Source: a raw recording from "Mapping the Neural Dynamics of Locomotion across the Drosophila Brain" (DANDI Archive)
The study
The authors image the whole brain of head-fixed adult female Drosophila for 30 min while each fly walks or rests on a tracked ball, to relate neural activity to walking onset, forward speed and turning.

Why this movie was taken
One of many flies recorded during spontaneous behaviour; no stimulus. Female, 3-4 days old; GCaMP6f (calcium; brighter is more) in all neurons (nSyb-Gal4), also carrying UAS-myr::tdTomato. Two-photon, 1.9 volumes/s; 152 frames, 0-80.33 s, from a stretch picked among those with most variable ball movement. Dorsal up, optic lobes at the sides. Top left: raw fluorescence averaged through depth, not motion corrected, 1.97 µm pixels. Others: motion-corrected, high-pass filtered, z-scored, atlas-registered activity in anterior (top right), middle (bottom left) and posterior (bottom right) slabs, smoothed in space and over 3 frames, so timing is blurred. Fine mottling is photon noise; single neurons are not resolved. The fly and ball are not shown. Ball movement (2 s bins) is mainly at about 4-8, 12-20, 24-30, 36-40, 44-48, 52-56, 58-64, 66-70 and 72-74 s (the last mostly turning); otherwise near rest.

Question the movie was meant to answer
Does brain activity change with walking, rest or turning, and if so where and when?

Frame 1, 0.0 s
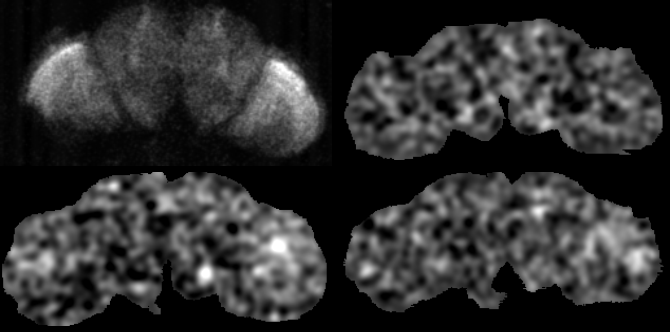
The system is the brain of a living adult fly, its two optic lobes flanking a central brain of densely interwoven neuropils. Nearly every neuron carries GCaMP6f, which brightens as calcium enters during spiking and synaptic activity, so each patch sums many neurites and terminals. Vision enters through the optic lobes; the central brain integrates it with internal state and sends commands through descending neurons to leg circuits in the nerve cord, which return signals about leg movement. Walking could therefore change brain activity through motor commands, feedback from the legs, neuromodulation or self-generated visual motion. The recording asks whether bouts and turns bring brain-wide or local changes.

The fly is now near rest, but the brain is not in a fully quiet state: calcium is slightly above average in all three slabs, most clearly in one optic lobe, with fine mottling that is mostly photon noise on top. A few foci stand out, one in that optic lobe and one beside the ventral midline in the middle slab, plus a broader lateral rise in the same lobe posteriorly. These may be local spontaneous activity or the remains of activity before the clip, and one frame cannot tell which. The optic lobes' bright outer rims in raw fluorescence probably reflect dense GCaMP-bearing neuropil and better optical access, rather than stronger activity.

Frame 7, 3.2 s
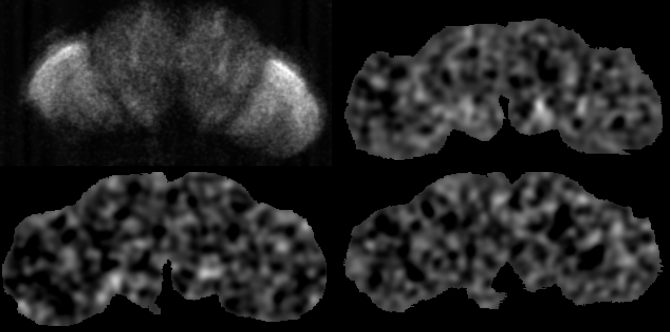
The resting brain grows quieter overall, while a small ventral region next to the midline stays active. Calcium falls in all three slabs and in both optic lobes, from slightly above average to well below it by about 3.5 s. In one lobe the bright middle-slab focus and the broader posterior rise lose much of their strength by 2.1 s, and the focus is below average by 3.2 s. A decline this widespread looks like the tail of activity that began before the movie, drawn out by GCaMP6f decay and the smoothing, more than the end of a purely local event.

The ventral central brain behaves differently. Its middle-slab focus weakens and broadens but remains at 3.2 s, and a neighbouring anterior focus peaks near 1.1 s and persists. Both outlast the three-frame smoothing, so they are probably real neural activity rather than photon noise. Weaker signal appears at the matching place across the midline, clearest around 1.1-1.6 s, hinting at a paired but unequal circuit. Its position suggests neuropil around the oesophagus or antennal lobe. With the fly near rest, grooming, feeding movements or odour could drive it, but none is shown. No brain-wide rise precedes the coming walk.

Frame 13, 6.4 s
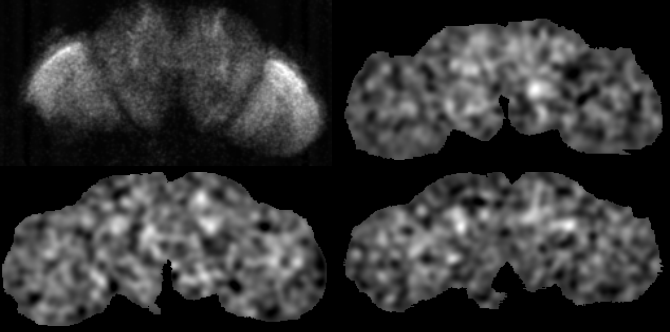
The brain shifts from quiet, local activity to a broad, roughly bilateral rise during the first walking bout. Until about 5.3 s most neuropil stays low, and matched dorsolateral parts of the posterior slab dip further. The ventral focus beside the midline instead strengthens in the middle slab from 3.7 to 5.3 s, so its activity is separable from the wider change; whether it relates to preparing to walk is unclear.

By 5.9 s calcium is rising across all three slabs, and by 6.4 s the rise is stronger in the central brain, with patches on both sides in the dorsal middle and posterior slabs and an unequal focus beside the anterior midline. The middle-slab optic lobes rise too. Other whole-fly-brain studies also report widespread activation during walking. Neuromodulation, copies of motor commands and leg feedback could all contribute. The 2 s ball bins and smoothing cannot show whether neural activity or movement came first.

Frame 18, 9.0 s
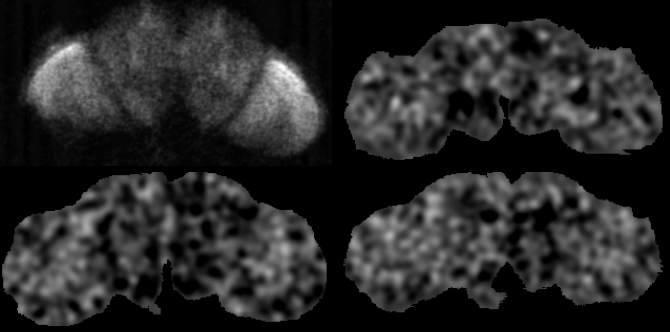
The brain-wide rise peaks in the walking bout and then collapses as the fly returns to near rest, fastest in the central brain. At 6.9-7.4 s activity is highest in the middle and posterior slabs, with a band on one side of the posterior central brain the strongest, while the anterior focus beside the midline is fading and is gone by 8.0 s. Both middle-slab optic lobes rise to a similar level by 6.9-8.0 s, one of them with a compact lateral focus at 7.4-8.0 s. That could be visual motion caused by the fly's own movement or a walking-related change in visual gain.

The central brain falls to half its peak by about 8.1 s, and by 9.0 s it is below average on both sides of the midline, including ventral anterior neuropil near the antennal lobes, more strongly on one side. The optic lobes fall about 0.9 s later. Loss of motor and leg-feedback drive, with GCaMP6f decay, probably explains the central fall; raw, unfiltered fluorescence drops as well, so the trough is not just a product of high-pass filtering.

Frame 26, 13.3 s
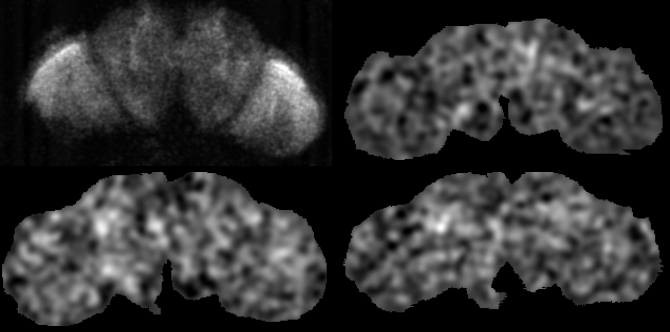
The resting brain sinks into a deeper trough, then switches back to broad activation as the second walking bout begins. At 9.0-9.6 s a narrow strip beside the midline, above the oesophagus in the middle slab, stays active, but by 10.6 s it is gone. The optic lobes, which had outlasted the central brain, also fall by 11.2-11.7 s. Matched dorsolateral posterior regions are now among the lowest, as they were just before the first bout, so this dip seems to belong to rest. One ventral focus beside the oesophagus stands out at 11.2-11.7 s, again separable from the wider state.

Between 11.7 and 12.8 s calcium rises in all three slabs. By 13.3 s the rise is uneven, strongest in the middle and dorsolateral posterior central brain on one side. Ventral anterior neuropil near the antennal lobe swings from trough to focus. Recurrence with a second bout strengthens the link to walking, probably through shared motor, feedback or arousal signals, though residual brain motion could add to local patches. Which came first remains unresolved.

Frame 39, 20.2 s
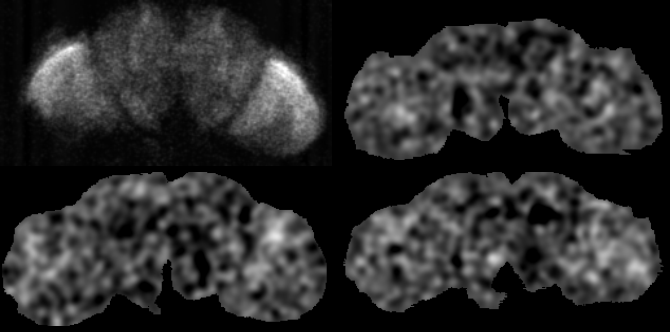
The central brain stays active through most of the second walking bout, but the emphasis moves between hemispheres before activity subsides. The dorsolateral posterior peak, on one side at 13.3 s, is far stronger on the other by 14.4-14.9 s, with a weaker partner across the midline, and that side stays raised until about 18 s. Turning is fastest just then (62 degrees/s in the 14-16 s bin), so unequal turning drive or lateralised sensory feedback could produce this, but turn direction is not recorded. Ventral neuropil beside the oesophagus is strong on one side at 14.4 s and on the opposite side by 15.4 s, so regions do not simply share one gain signal.

Both optic lobes brighten in the middle slab by 17.0-18.1 s and remain raised while the dorsal central brain falls by 19.2 s, as forward walking slows to 0.7 mm/s. Ventral neuropil on both sides of the oesophagus also peaks late, at 18.1-18.6 s. In other work an octopaminergic component linking optic lobe and perioesophageal neuropil follows walking closely [PMC10168698], so slow modulation could hold both up here, as could visual activity. By 20.2 s the formerly strongest posterior region is a deep trough, and raw fluorescence has fallen too, so filtering is not its only cause.

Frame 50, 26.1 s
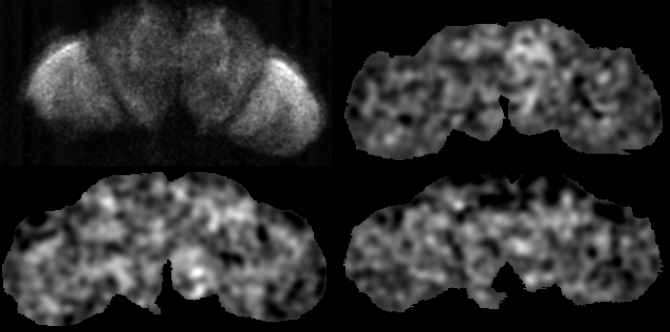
The resting brain passes through its third trough, shifts bodily as movement begins, and is then recruited again by the third walking bout. From 21.3 to 23.4 s calcium falls in all three slabs, including the optic lobes, with deep minima on both sides of the oesophagus in the middle slab and in ventral anterior neuropil near the antennal lobes. Dorsolateral posterior neuropil begins to recover on one side by 23.4 s. From about 24 s, however, comparison between hemispheres is unsafe: the raw brain jumps by about 3.6 µm at 24.5 s, lies about 3 µm the other way by 25.5 s, and the posterior dorsal rim goes dark on both sides. The sharp anterior dip at 24.5 s and the uneven recovery at 25.0 s probably owe much to this displacement.

By 26.1 s, with the displacement below 2 µm, recruitment is clear: the central brain is broadly raised, strongest in ventral neuropil on one side of the oesophagus, with a same-side anterior rise near the midline. That ventral area was in trough at 23.4 s, so here it follows walking state, probably through leg feedback or motor-related drive. The optic lobes rise about 0.4-0.9 s after the dorsal centre, suggesting visual or slower modulatory input, although the displacement could have delayed them.

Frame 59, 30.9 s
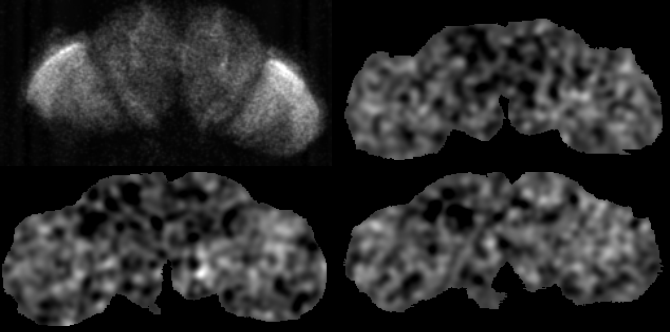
The third walking bout becomes strongly one-sided, then the central brain falls back toward rest while a local ventral focus persists. At 26.6 s calcium is highest on one side in anterior neuropil near the midline and in dorsolateral middle and posterior neuropil. By 27.7 s the posterior rise has narrowed to an intense focus, which is gone by 28.7 s. Lateralised turning drive or feedback could explain this, but brief local brain motion remains possible; the posterior rim's darkening had largely reversed by 26.6 s.

The optic lobes strengthen between 28.7 and 29.8 s and stay raised at 30.9 s as the dorsal central brain drops, a third centre-first decline. The deepest posterior trough lies opposite this bout's peak, so filter rebound from a large rise is unlikely to explain it alone.

The ventral focus beside the oesophagus, briefly joined by a weaker partner at 29.3 s, lasts into rest, so my earlier reading that it follows walking state was too simple.

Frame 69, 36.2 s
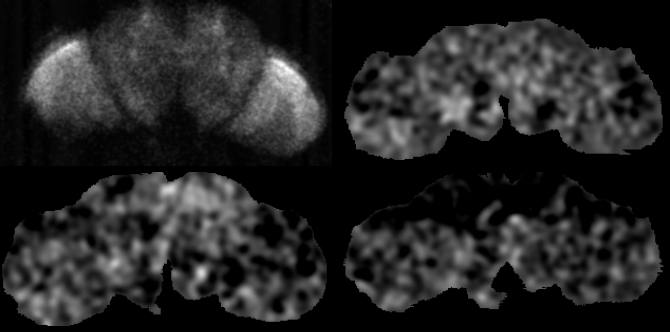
The resting brain sinks into its fourth trough, regains ventral anterior activity shortly before the next walking bout, and is then physically displaced as that bout begins. From 31.9 to 33.5 s, calcium is low in matched dorsal regions of the middle and posterior slabs, and the optic lobes lose their late elevation. The ventral focus beside the oesophagus fades until it is barely detectable around 35 s, then strengthens at 36.2 s as movement resumes.

Ventral anterior neuropil near the antennal lobe brightens on one side by 34.6 s, with a weaker partner, and is still raised at 36.2 s. This precedes the main movement bin by more than 1 s, but the raw brain already jumps by about 2.4 µm at 35.1 s, so body movement had probably begun and the lead over it is within the smoothing. A jump in the same direction at the previous onset lowered this region, so the rise is probably neural, driven by small leg movements, sensory input or preparation.

At 36.2 s the anterior and dorsal midline central brain look raised and the lateral optic lobes low, but the raw brain is then displaced by about 3.5 µm and the posterior dorsal rim goes dark on both sides as the dorsal middle slab brightens. Brain displacement explains this pattern better than neural silencing or recruitment of the centre first.

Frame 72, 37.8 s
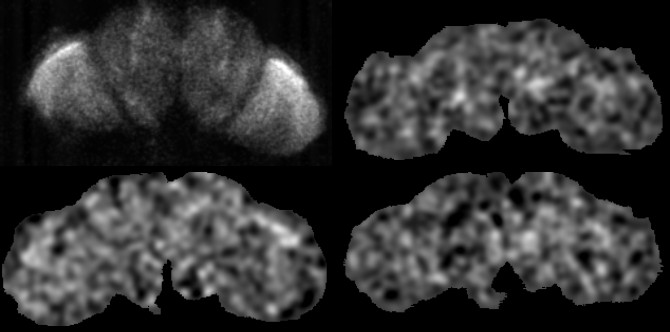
The brain settles from the displacement at bout onset into a more even active state as the fourth walking bout continues. The dark posterior dorsal rim largely refills by 37.2 s, sooner on one side, while the matching dorsal midline rise in the middle slab fades. The raw brain is still about 2 µm out of place at 37.2-37.8 s and is nearly back by 38.3 s, which supports displacement rather than neural silencing as the cause of the dark rim.

The ventral anterior focus near the antennal lobe outlasts the largest displacement, staying strong through 37.2 s and weakening a little by 37.8 s, as a focus on the opposite side becomes clearer. This persistence favours real activity, now more bilateral, perhaps driven by sensory input or walking feedback. The middle-slab focus beside the oesophagus also stays above average, only slightly weaker by 37.8 s.

Both optic lobes rise by 37.2-37.8 s, most clearly in lateral patches of the middle slab. Delayed visual or modulatory drive could explain this, but because displacement may have lowered them at 36.2 s, their delay at this onset is uncertain.

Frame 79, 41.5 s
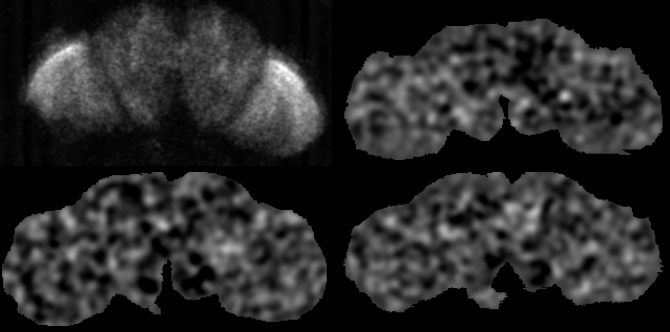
The central brain reaches its peak late in the fourth bout, when the fly has stopped advancing and mainly turns, then falls quickly as it comes to rest. From 38.3 to 39.4 s, calcium rises across the middle slab around the midline and in posterior neuropil, strongest on one side above the oesophagus and dorsolaterally. The ventral anterior focus near the antennal lobe is strong again at 38.8-39.4 s, but on the opposite side from this posterior peak. The 38-40 s bin holds turning at 57 degrees/s with no forward walking, so turning drive or its feedback could explain both the sustained rise and the asymmetry, though turn direction is not recorded and no single hemisphere dominates throughout.

By 40.4 s these peaks are gone, and matched minima appear on both sides of the oesophagus in the middle slab, deepening through 41.0-41.5 s, where ventral foci had been active at 39.4 s. Loss of movement-related drive is the likely cause. A sharp, one-sided anterior trough at 40.4-41.0 s comes while the raw brain is steady to within about 1 µm, so tissue shift is not needed to explain it. The optic lobes vary during the central peak but again fall later, reaching half their fall about 0.5-0.8 s after the dorsal centre.

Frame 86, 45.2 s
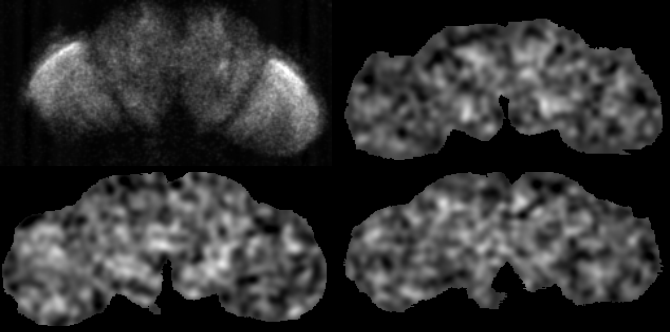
The resting brain reaches its fifth trough while ventral neuropil on one side stays active, then is recruited broadly as the fifth walking bout begins. From 42.0 to 43.6 s calcium falls in the middle-slab optic lobes and dorsolateral posterior neuropil, the latter staying low longer on one side. Dorsomedial posterior neuropil on that side is spared until about 43.6 s, so rest does not silence every region equally.

Ventral anterior neuropil near one antennal lobe is raised from about 42.0 s through 44.7 s, and a compact same-side focus beside the oesophagus peaks near 43.6 s. As before the fourth bout, this precedes the broad rise, though odour, feeding or small leg movements could drive it as well as preparation.

By 44.7 s posterior midline neuropil recovers, and by 45.2 s both sides of the oesophagus and anterior ventral neuropil are active. One optic lobe rises almost with the centre. The posterior dorsal rim does not darken strongly this time, favouring neural recruitment over displacement.

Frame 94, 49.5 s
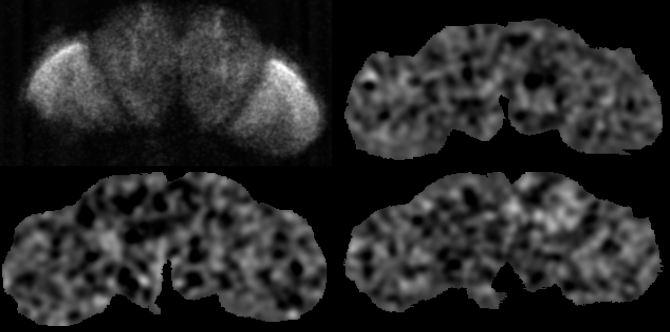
The brain reaches a broad, roughly bilateral peak in the fifth walking bout, then empties centre first as the fly returns to rest. At 46.8 s calcium is high across dorsal and ventral middle-slab neuropil on both sides, while the anterior rise is stronger on one side of the midline.

The dorsal centre falls by 47.3 s, but both middle-slab optic lobes stay raised through 47.9 s and drop only by 48.9 s, about 0.9 s later at half-fall. This repeats the order of the earlier bouts and suggests that visual or slower modulatory drive usually outlasts motor and leg-feedback drive.

By 49.5 s the dorsal middle slab is in a deep trough. Dorsal posterior neuropil on one side instead stays raised to about 48.9 s, after its partner across the midline has fallen, and is already fading by 49.5 s. The fly still shifts slightly in this bin (0.4 mm/s backward, 7 degrees/s), so this could be a lingering movement signal or a slower local decay rather than activity belonging to rest. The raw brain moved only about 1 µm at this bout's onset and is steady within that now, so displacement is an unlikely cause.

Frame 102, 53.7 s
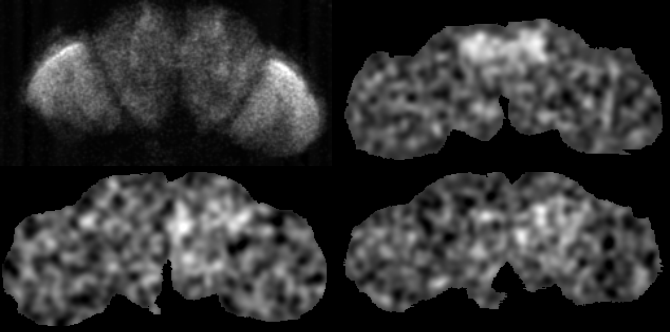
The resting brain reaches its sixth trough and is then recruited sharply, unevenly across the midline, as the sixth walking bout begins. The one-sided dorsal posterior elevation left over from the fifth bout is gone by 51.1 s. Paired ventral foci on one side of the oesophagus also disappear after 50.0 s. By 51.6-52.1 s matched dorsolateral posterior regions and ventral anterior neuropil are low, without the ventral anterior lead seen before bouts four and five, so that lead is not required for walking.

A weak midline rise above the oesophagus at 52.1 s intensifies by 53.2 s. Dorsal anterior neuropil brightens on both sides, probably superior protocerebrum or mushroom body lobes, while posterior activity favours one hemisphere. Motor-related drive, leg feedback or arousal could contribute. The posterior rim stays intact, arguing against a large displacement, although smaller tissue shifts remain possible. The optic lobes lag again.

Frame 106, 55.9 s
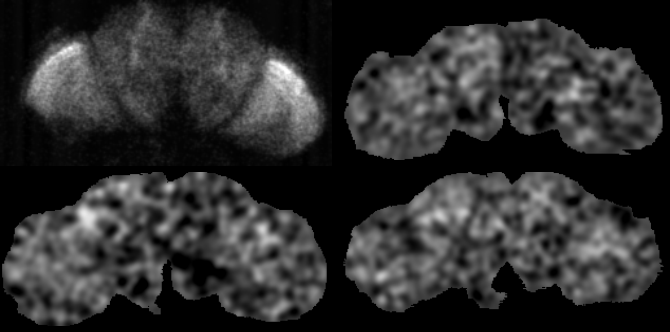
The central brain passes its peak late in the sixth walking bout, as activity moves from one hemisphere to the other and then drains away. At 53.7 s the middle and posterior rise is stronger on one side, while dorsal anterior neuropil is active on both. By 54.3-54.8 s the opposite hemisphere is recruited: posterior foci become paired, and a compact dorsolateral middle-slab focus, possibly in the lateral horn or adjacent protocerebrum, becomes the strongest site. This handover resembles the second bout and could follow a change in turning drive or sensory feedback, but turn direction is not shown.

By 55.9 s ventral anterior neuropil is low on both sides and a deep trough lies beside the oesophagus on the hemisphere active first, while the dorsolateral focus fades more slowly. The optic lobes stay relatively raised, and one recovers posteriorly from its 53.7 s low, so the centre again falls first. The fall starts within the last movement bin, so walking may already have been slowing.

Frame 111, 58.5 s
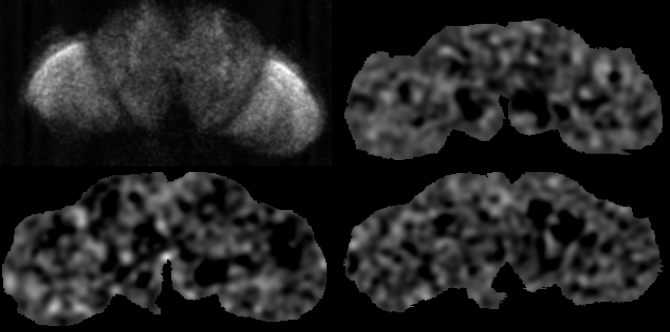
The resting brain sinks into its seventh trough, deepest in the hemisphere that led the sixth bout. Dorsolateral posterior neuropil there drops steeply to its floor by about 57.5 s and stays there through 58.5 s, while its partner across the midline falls less. Because that hemisphere was active first, its earlier loss of drive and GCaMP6f decay could explain the imbalance, with filter rebound adding to it. Ventral anterior neuropil near both antennal lobes also deepens into matched minima, again without a lead like that before bouts four and five.

The optic lobes do not empty as units: one holds its posterior rise until about 56.9 s, and its ventral middle-slab part stays raised to 58.0 s while the dorsolateral part drops. The opposite dorsolateral middle-slab focus shrinks to a remnant.

A small midline focus just above the oesophagus brightens at 58.0-58.5 s. A similar rise preceded the sixth bout, so it may be early recruitment, but no broad activation is visible although the next movement bin has begun.

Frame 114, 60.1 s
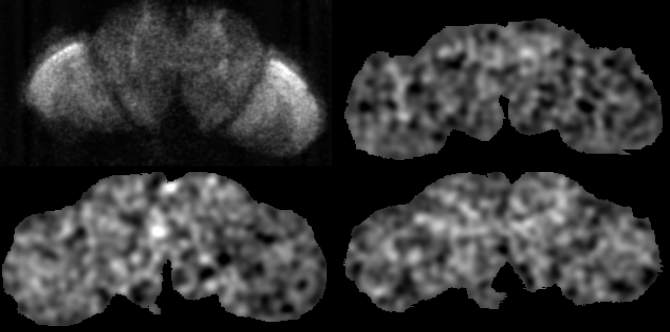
The resting brain is recruited out of its seventh trough as the seventh walking bout begins, with the midline central brain leading. By 59.1 s neuropil along the dorsal midline of the middle slab is rising. By 60.1 s calcium is broadly raised in the central brain of all three slabs, with an intense focus well above the oesophagus, possibly in or near the central complex. The small focus just above the oesophagus fades meanwhile, so it was not the seed of this rise, as I suggested; the more dorsal focus is the better candidate.

The matched ventral anterior minima fill by 59.6 s without a preceding lead. The hemisphere with the deepest trough catches up posteriorly by 60.1 s, but its ventral neuropil beside the oesophagus and its middle-slab optic lobe still lag, while the opposite optic lobe is already raised. Unequal motor-related drive, feedback or leftover filter rebound could explain this. The posterior rim stays intact, arguing against large displacement, although the bright dorsal midline edge may include tissue shift.

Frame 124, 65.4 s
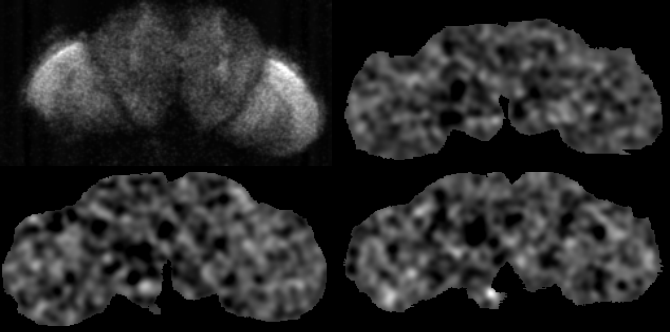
The central brain sustains a lateralised seventh walking bout, then falls into its eighth trough as the fly comes to rest. The hemisphere whose ventral neuropil lagged at 60.1 s now dominates: by 61.2-61.7 s its dorsomedial posterior neuropil is strongest, and it stays raised through 64.4 s. This duration argues against noise or a brief onset displacement. The bout includes fast turning (61-67 degrees/s from 60 to 64 s), so lateralised turning drive or feedback is possible, but turn direction is not recorded, and the same side was the stronger in most earlier bouts, so a standing difference between hemispheres fits as well. Paired ventral foci flank the oesophagus from 61.2 to 62.8 s, probably reflecting shared motor or leg-feedback drive; the one on the dominant side outlasts its partner to 64.4 s. The same-side optic lobe develops a late middle-slab focus near 63.8 s.

By 65.4 s the posterior peak is gone, while the optic lobes fall less. The deepest minima lie opposite that peak, as after the third bout, so rebound from the local peak cannot easily explain them. Ventral neuropil there remains active below the oesophagus, with a new posterior focus, probably in the gnathal ganglia. Feeding or grooming circuits could contribute, but tissue shift at that edge is possible.

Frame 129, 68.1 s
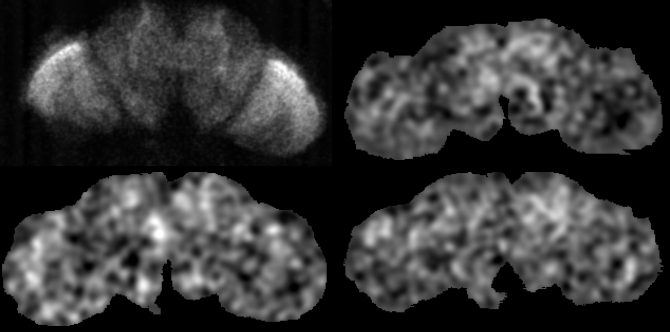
The resting brain reaches the bottom of its eighth trough, then is recruited into the eighth walking bout, with one ventral region active well before the rest. From 65.4 to 66.5 s calcium stays very low around the oesophagus in the middle slab and in dorsomedial posterior neuropil. The posterior ventral focus fades within about 1 s, so it was a brief event, possibly tissue shift, and weak evidence for feeding or grooming circuits.

Across the midline, a ventral focus beside the oesophagus appears at 66.0 s and is strong through 67.6 s while its surroundings remain in trough. It begins near the start of the movement bin, so preparation or early leg feedback could drive it.

Broad recruitment follows at 67.6-68.1 s, strongest at the midline above the oesophagus, with dorsal anterior neuropil rising too. Posterior activity again favours the hemisphere that dominated the seventh bout. One optic lobe brightens almost with the centre, while the other stays low anteriorly, so optic-lobe lag is not a fixed rule.

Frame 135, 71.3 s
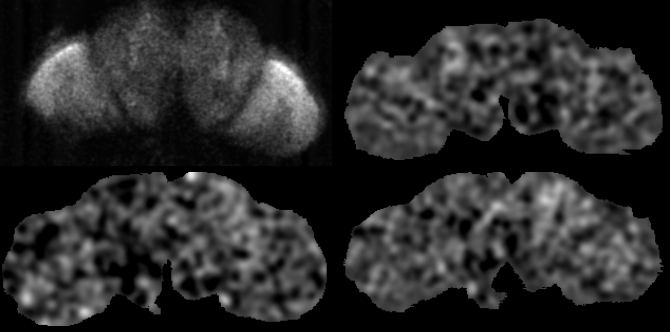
The central brain peaks early in the eighth walking bout, narrows to one hemisphere and then falls into its ninth trough. The midline rise above the oesophagus fades from 68.6 s, while dorsomedial posterior neuropil in the hemisphere that dominated the seventh bout peaks at 68.6-69.2 s and contracts more slowly, remaining above average in a small area at 71.3 s. A same-side lateral focus in the middle slab, near the optic lobe, follows at 69.2-69.7 s. That side's posterior neuropil has been the stronger in nearly every bout, so a standing difference between hemispheres is as likely as a turning signal in this one; turn direction is not recorded.

The ventral focus beside the oesophagus that preceded recruitment falls to about half its peak by 68.6 s, as a focus on the opposite side takes over through 69.7 s, so it marks the start of the bout more than its whole course. By 71.3 s the middle slab around the oesophagus is deeply low, most on the side opposite the posterior peak, but ventral anterior neuropil is lowest on the peak's own side. Lost walking drive probably acts with region-specific decay and filter rebound. One optic lobe empties dorsally but not ventrally.

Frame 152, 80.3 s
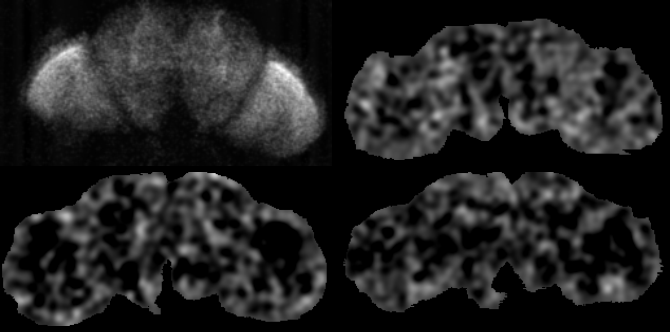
The ninth bout, mostly turning, recruits the central brain unevenly, and the long rest after it lets the optic lobes sink very low. At 72.9 s anterior dorsal and middle-slab neuropil rise more in the hemisphere that led the previous two bouts, with ventral foci flanking the oesophagus. Dorsal posterior neuropil then rises on both sides, more strongly in that hemisphere, and peaks at 73.4-73.9 s, within the movement bin; there a ring, possibly around the mushroom body calyx, shrinks to a small fading focus by 75.5 s. This fits lateralised turning signals, but the same side was the stronger in the walking bouts too, and turn direction is not recorded.

By 77.1 s that region is in trough. In the middle slab the optic lobes rise only weakly, one of them never passing its average, then both sink along with the dorsal centre, and dark areas spread through both by 78-80 s, perhaps through lost visual or arousal drive. Anterior ventral neuropil partly recovers. In the last frame the raw brain jumps by about 3.5 µm, as at two earlier onsets, so movement may be resuming. Across the movie, walking brings broad, uneven recruitment and rest withdraws it, but neither direction of cause nor turn coding is settled.

